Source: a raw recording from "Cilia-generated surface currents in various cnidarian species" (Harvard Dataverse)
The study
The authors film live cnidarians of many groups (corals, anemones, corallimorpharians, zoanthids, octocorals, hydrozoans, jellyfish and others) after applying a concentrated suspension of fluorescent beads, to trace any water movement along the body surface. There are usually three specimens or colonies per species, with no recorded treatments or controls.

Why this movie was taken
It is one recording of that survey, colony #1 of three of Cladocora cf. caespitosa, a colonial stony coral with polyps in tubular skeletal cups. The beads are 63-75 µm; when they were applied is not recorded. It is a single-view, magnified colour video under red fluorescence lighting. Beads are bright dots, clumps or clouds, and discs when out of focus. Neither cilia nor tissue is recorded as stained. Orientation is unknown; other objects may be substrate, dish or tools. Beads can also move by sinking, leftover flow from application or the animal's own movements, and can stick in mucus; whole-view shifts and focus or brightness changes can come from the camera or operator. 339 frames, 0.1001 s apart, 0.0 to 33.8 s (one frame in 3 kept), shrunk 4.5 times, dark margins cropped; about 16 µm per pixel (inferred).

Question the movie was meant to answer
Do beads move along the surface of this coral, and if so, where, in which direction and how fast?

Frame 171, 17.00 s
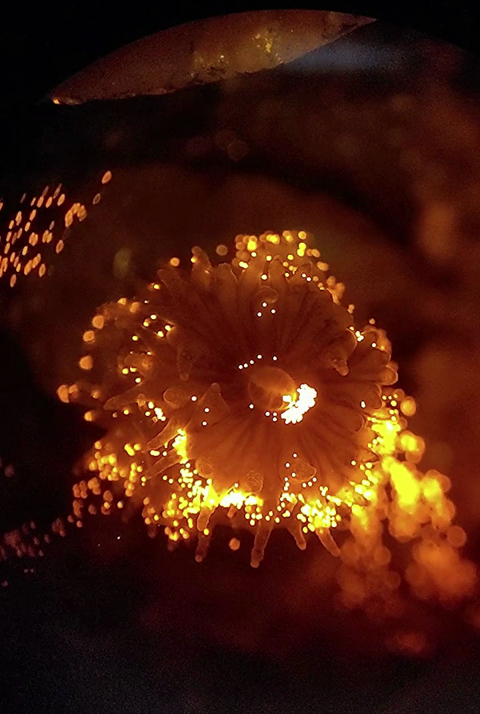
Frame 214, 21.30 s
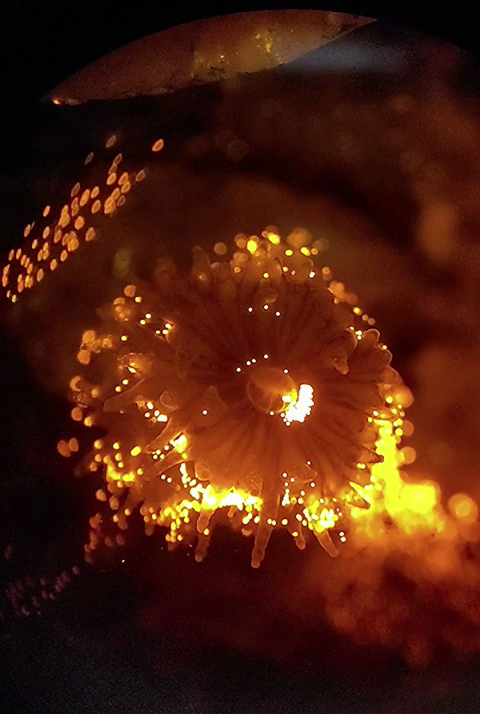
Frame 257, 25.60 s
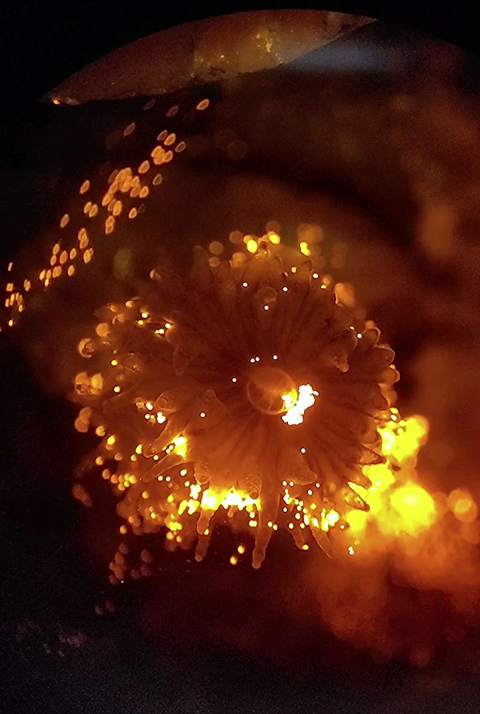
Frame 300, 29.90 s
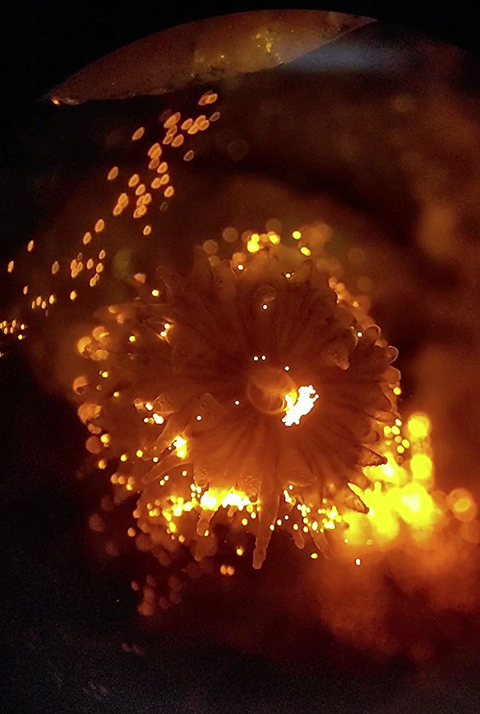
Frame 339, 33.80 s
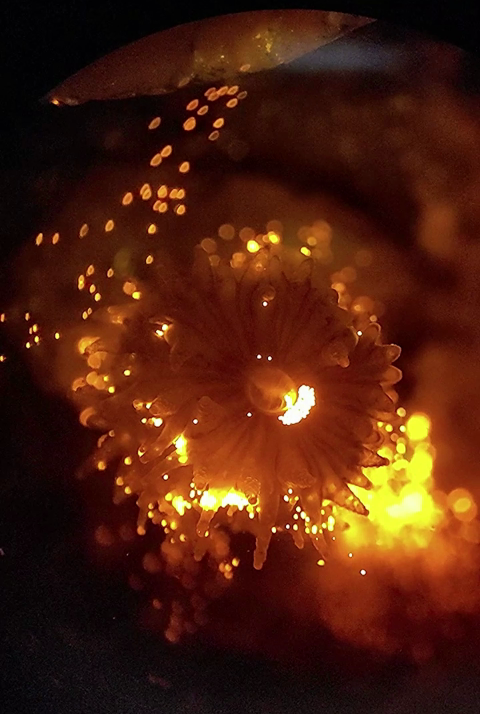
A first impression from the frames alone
Mouth-edge flow splits at a near-still point opposite the patch and rejoins at the patch. The frames show a short chain of beads on the far lip breaking up in both directions from about 21 s. The bead at one end rounds the mouth one way. The bead at the other end moves onto the mouth's face toward the patch. The two middle beads hardly move until the end and slowly separate. Together with beads joining the patch from both sides, this suggests the mouth rim has a dividing point at one end and a collecting point at the other, rather than a radial pattern. Anthozoan polyps are known to have a directive (bilateral) axis through the mouth. That this flow axis matches it is a guess. The notes describe the separate movements but not the polarity.

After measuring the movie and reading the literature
Beads circle one coral mouth in both directions
On one coral polyp, beads at the edge of the mouth creep away from a slow region in opposite directions, mostly towards one clump, but only a few beads mark one of the two routes and the cause was not tested.

What decides between causes could not be tested: the polyp was not rotated, cilia are not visible, and the mouth opening and mesenteries are not resolved. The split was seen in one polyp and repeated in neither of the two other movies.

The polyp carries beads outward over much of its disc, while a ring of beads stays at the edge of the domed mouth. From about 20 s five far-side beads separate. One rounds the lower side but never reaches the clump; one rounds the upper side to the clump edge; one crosses the dome to a bright spot beside the clump. The two between them creep about 0.23 mm, both the same way, so they are slow rather than still.

Over the whole movie, a single dividing angle fits the turning direction of 57 of 65 moving rim tracks in frames 1-60, 35 of 35 in 61-140 and 17 of 18 in 141-339. The middle figure is weak, because 34 of those 35 turn the same way. After frame 60 just four tracks mark the upper route, two of them barely moving. Tracks may be fragments of the same bead. Shifting the assumed mouth centre by 6 px moves the divide by tens of degrees, so its position opposite the clump is only approximate. Beads also leave just beyond the clump, so it collects imperfectly.

A lone collecting site on a ring requires a divide somewhere, so the divide adds little evidence for an anatomical axis. The favoured inference is an off-centre inflow driven by the animal. Sinking on a tilted dome predicts the same pattern and remains open. A background current is less likely: off-polyp beads at top left went from 330 um/s leftward to 171 rightward without changing the sign of rim turning, though lower-side rim speed did rise from 43 to 107 um/s.

In colony 2, 21 of 23 tracks on one side of the rim head for the clump, slowest on the far side. The other side has three tracks and no consistent direction, so there is no second example of a split. Colony 3 is unresolved.

Individual bead tracks rather than averages show the opposite motions, but one camera view of a dome distorts angles and mixes heights, especially early, when many beads lie above the surface.

The source paper (PMC13111671) already reports toward- and away-from-mouth domains and an isolated mouth area in Cladocora. Two-way turning along the rim was not in the passages read; its maps could not be viewed. The directive-axis link remains a guess.

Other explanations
1. Tilt plus sinking beads sliding to the low side of the dome (about 0.25). For: a uniform push over a ring gives the same divide-and-collect pattern; near-mouth fits give a push at 37-64 deg against a clump direction of 21 deg; clumps at the right edge slump to lower right. Against: upper-disc beads leave up the image in the same frames. Not tested: tilt unknown.

2. Residual or background current (about 0.1). For: lower-side rim speed rose from 43 to 107 um/s while top-left drift turned from leftward to rightward. Against: rim sign was the same under leftward drift; colony 2 moving off-polyp beads at right and bottom do not head toward its clump, though its top beads move right.

3. Mucus raft drawn to the clump (about 0.05). For: clump persists. Against: beads loop and separate individually. Mucus not visible, so not excluded.

4. Drift, splicing, projection or averaging as the cause of the main motions: drift rejected; individual tracks, not averages, show opposite motion. But a single view of a domed mouth can distort angles and speeds and mix beads above the surface with rim beads, especially in frames 1-60.

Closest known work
PMC13111671 (opened in part), nearest: same data; toward and away domains and an isolated mouth area in Cladocora. What is left: two-way turning along the mouth rim in one polyp, not described in the passages read.

PMC13319206 (keyword passages opened): black corals; flow toward the mouth then laterally to tentacles, vortices and occasional ejection; no rim divide in the passages read.

PMC8419960 (search abstract only): anemone siphonoglyphs that drive water in, with biradial or bilateral symmetry; anatomical basis for an asymmetric mouth, no surface rim flow in the abstract.

PMC7200650 (search abstract only): ciliary vortices on Porites.

Yonge 1928-29 and Lewis & Price are cited in the source paper; not opened.

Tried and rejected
- Camera drift: rejected.
- Pure bulk drift: weakened, not eliminated.
- Radial flow plus uniform push: explains 28-50% of squared velocity, incomplete.
- Precise dividing angle: rejected as a claim after the centre-shift test.
- My first colony 2 background medians (1-19 um/s) mixed in stuck beads; moving beads give 11-61 um/s.
- First background attempt failed on a software argument, replaced by tracking.
- Mouth axis: by eye only; dome nearly round later.
- Colony 3: tracked and plotted, no usable rim polarity.

